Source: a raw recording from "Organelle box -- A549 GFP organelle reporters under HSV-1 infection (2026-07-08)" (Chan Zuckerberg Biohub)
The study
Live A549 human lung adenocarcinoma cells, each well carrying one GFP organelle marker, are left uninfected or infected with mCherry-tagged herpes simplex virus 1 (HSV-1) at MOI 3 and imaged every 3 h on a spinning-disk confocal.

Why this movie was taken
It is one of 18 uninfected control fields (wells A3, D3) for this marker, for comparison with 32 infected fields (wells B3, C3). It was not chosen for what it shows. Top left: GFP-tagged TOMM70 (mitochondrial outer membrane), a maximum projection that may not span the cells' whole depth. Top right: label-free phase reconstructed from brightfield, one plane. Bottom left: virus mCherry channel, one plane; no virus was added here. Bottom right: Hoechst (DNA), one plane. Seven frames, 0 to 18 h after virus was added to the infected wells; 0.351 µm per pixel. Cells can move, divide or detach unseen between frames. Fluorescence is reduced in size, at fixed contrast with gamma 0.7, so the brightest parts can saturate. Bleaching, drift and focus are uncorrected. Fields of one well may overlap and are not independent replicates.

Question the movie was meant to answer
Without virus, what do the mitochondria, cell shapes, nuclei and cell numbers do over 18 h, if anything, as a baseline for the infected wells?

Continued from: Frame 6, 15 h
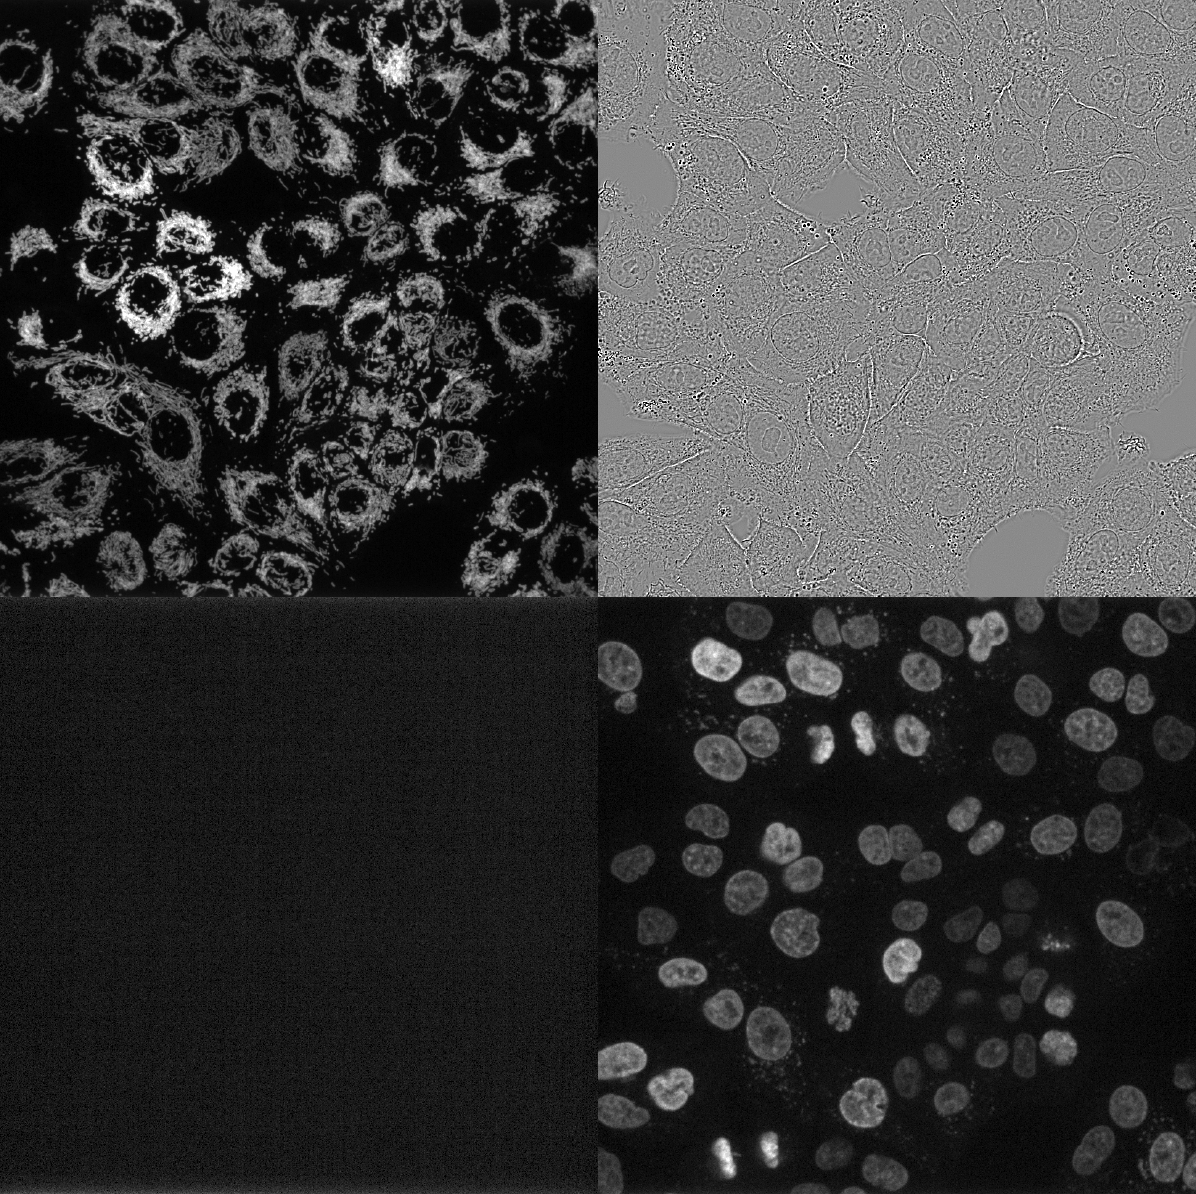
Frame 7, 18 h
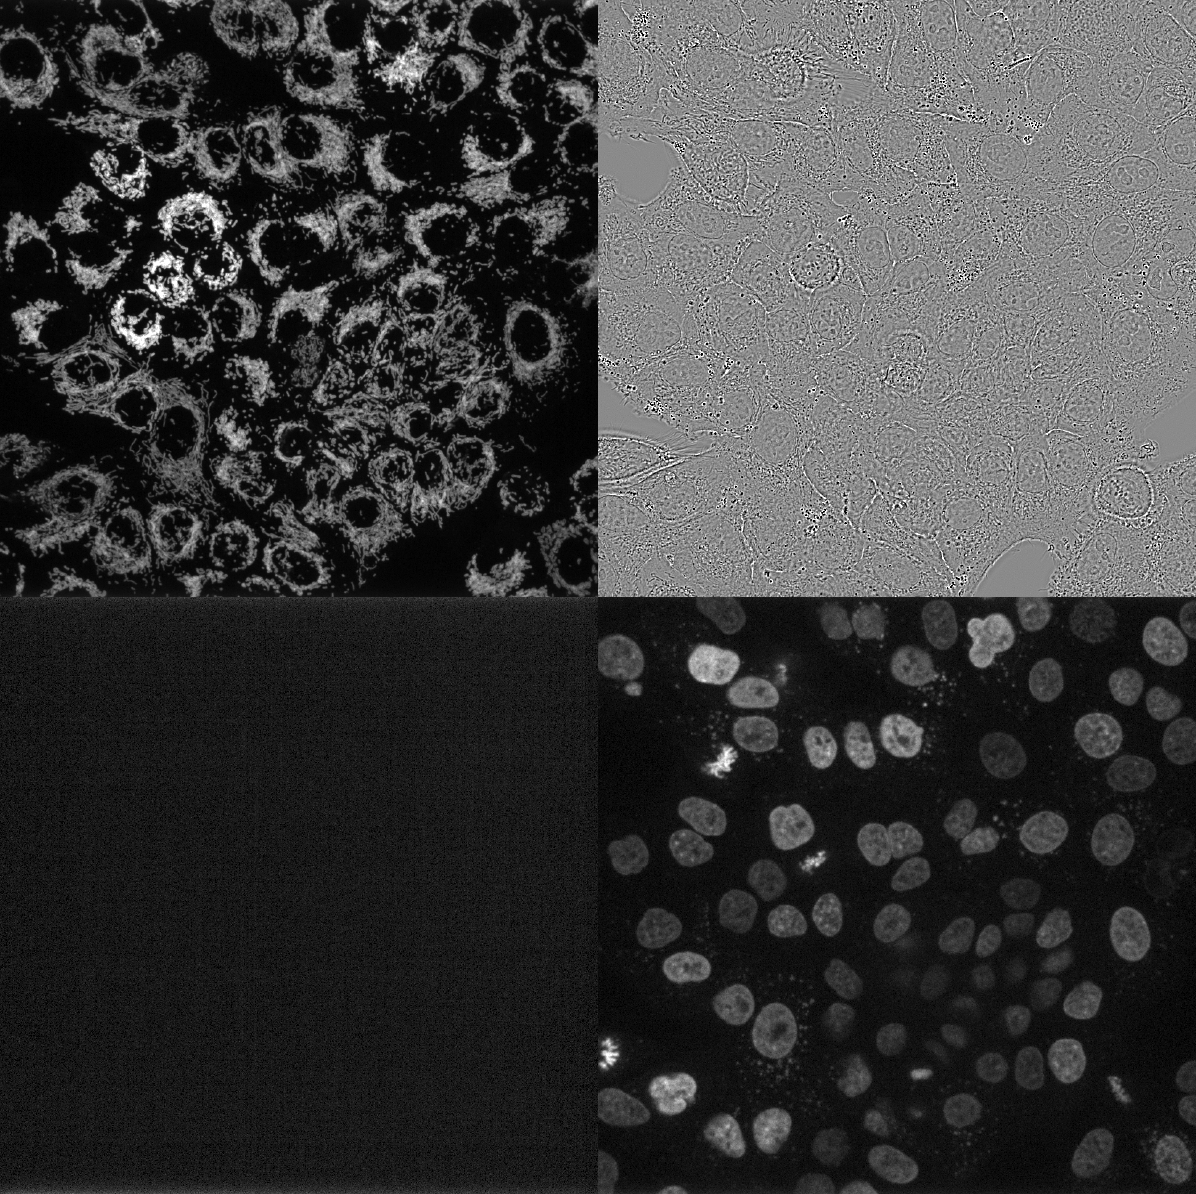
The uninfected population is still dividing briskly at 18 h, with condensed chromosomes in at least six cells. Two bright TOMM70 cells have entered mitosis: one is rounded around a compact chromosome plate, probably in metaphase, and the other holds irregular chromosomes, probably in prometaphase. A rounded cell near the lower-right gap has a similar plate, with its mitochondria as scattered short rods. A left-edge cell has condensed irregular chromosomes, and a small cell below the tight group holds a compact bar, a metaphase plate or one set of a separating pair. In the upper island a cell has rounded on retraction fibres over a blurred, condensed DNA mass. Another, whose 15 h nucleus is gone, is pinched into two round bodies, each with a blurred Hoechst patch, so it is probably in telophase above the imaged plane.

The 15 h telophase pairs have become interphase nuclei, and both the prometaphase cell and the rounded cell beside the tight group have probably left daughter pairs. Two neighbouring large nuclei, one in a bright TOMM70 cell, have each probably given two smaller ones.

Migration and spreading have closed the central gap and left about 2% of the field bare. Interphase mitochondria keep their threads, rods and perinuclear crescents, and mCherry stays at background. The baseline is therefore growth, with local mitochondrial redistribution and cell rounding attributable to mitosis, so rounding alone cannot indicate infection.

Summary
A549 cells spread, migrate and divide, partitioning their mitochondria at each mitosis. Over 18 h this uninfected field went from islands with bare gaps to a nearly continuous sheet. A rounded mitotic cell at 0 h had apparently left two nuclei by 3 h. Two cells at 9 h and two at 15 h showed separated or separating chromosome sets, which became interphase nuclei by the next frame. At least six cells had condensed chromosomes at 18 h. Many other divisions are inferred only from new nuclear pairs.

TOMM70 shows a repeated mitochondrial cycle: interphase threads and short rods, scattered short rods in rounded mitotic cells, then perinuclear clusters and crescents as daughters respread. Fission through CDK1 and DRP1 (PMC11977278), followed by microtubule transport, probably explains this but was not tested. In one division that could be measured, each daughter received about half the parent's TOMM70 signal. Bare area fell steadily, from about 23% of the field at 0 h to 9% at 9 h and 2% at 18 h, when the central gap had closed. One vesicle-filled, possibly stressed cell survived, and mCherry stayed at background throughout.

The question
The movie answers this clearly in kind but only partly in quantity. Without virus, interphase mitochondria kept their mixed form in all frames, with no population-wide fragmentation or collapse. Perinuclear rings and crescents were nevertheless common from 0 h onward. Cells rounded mainly for mitosis and then respread (9 to 12 h, 15 to 18 h). Most interphase nuclei stayed oval, a few were lobed, and mitotic chromatin condensed transiently. Nuclei in view rose from roughly 55 at 0 h to roughly 90 at 18 h, through division plus some migration across the field edges. Approximate automated counts also rose in two other control fields, by about a third and a half, but not in one infected field, where mCherry appeared. One field, 3 h sampling and single-plane Hoechst prevent a reliable division rate, death rate or well average.

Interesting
1. The vesicle-filled marginal cell keeps two very faint nuclei from 0 to 18 h without detaching, so it is probably binucleate; its mitochondria mass beside them, around a round Hoechst-free body. It could export Hoechst through ABCG2, as a side population of about 6% of A549 cells is reported to do (PMC6000669), or be senescent or damaged; confidence is low. Inhibiting ABCG2 with Ko143, then fixing and staining for DNA and senescence markers, would separate these.

2. A small DNA body about 8 µm across stays beside one upper-left nucleus from 0 to 12 h, then shrinks to about 6.5 µm at 15 h and 5 µm at 18 h while its Hoechst brightens several-fold and its outline fades in phase. It is probably a large micronucleus from one or more missegregated chromosomes (moderate confidence). Compaction could follow envelope rupture, which is frequent and irreversible in micronuclei (PMC8080619), though focus may contribute. Lamin, centromere and cGAS staining would test this; cGAS matters for DNA-virus sensing.

3. A large cell at the lower left of the island has unusually long mitochondrial threads, clear from 6 h to 18 h, and does not divide in that time. Hoechst puncta gather around its nucleus from 6 h, but similar puncta surround many other nuclei from 0 h and roughly double across the field by 18 h, so they are not special to this cell. Fusion associated with G1/S (PMC4441460) is possible (low confidence), and the puncta could be lysosomal dye, mitochondrial DNA or contamination. A FUCCI reporter, lysosome and TFAM labels, and a mycoplasma test would distinguish them.

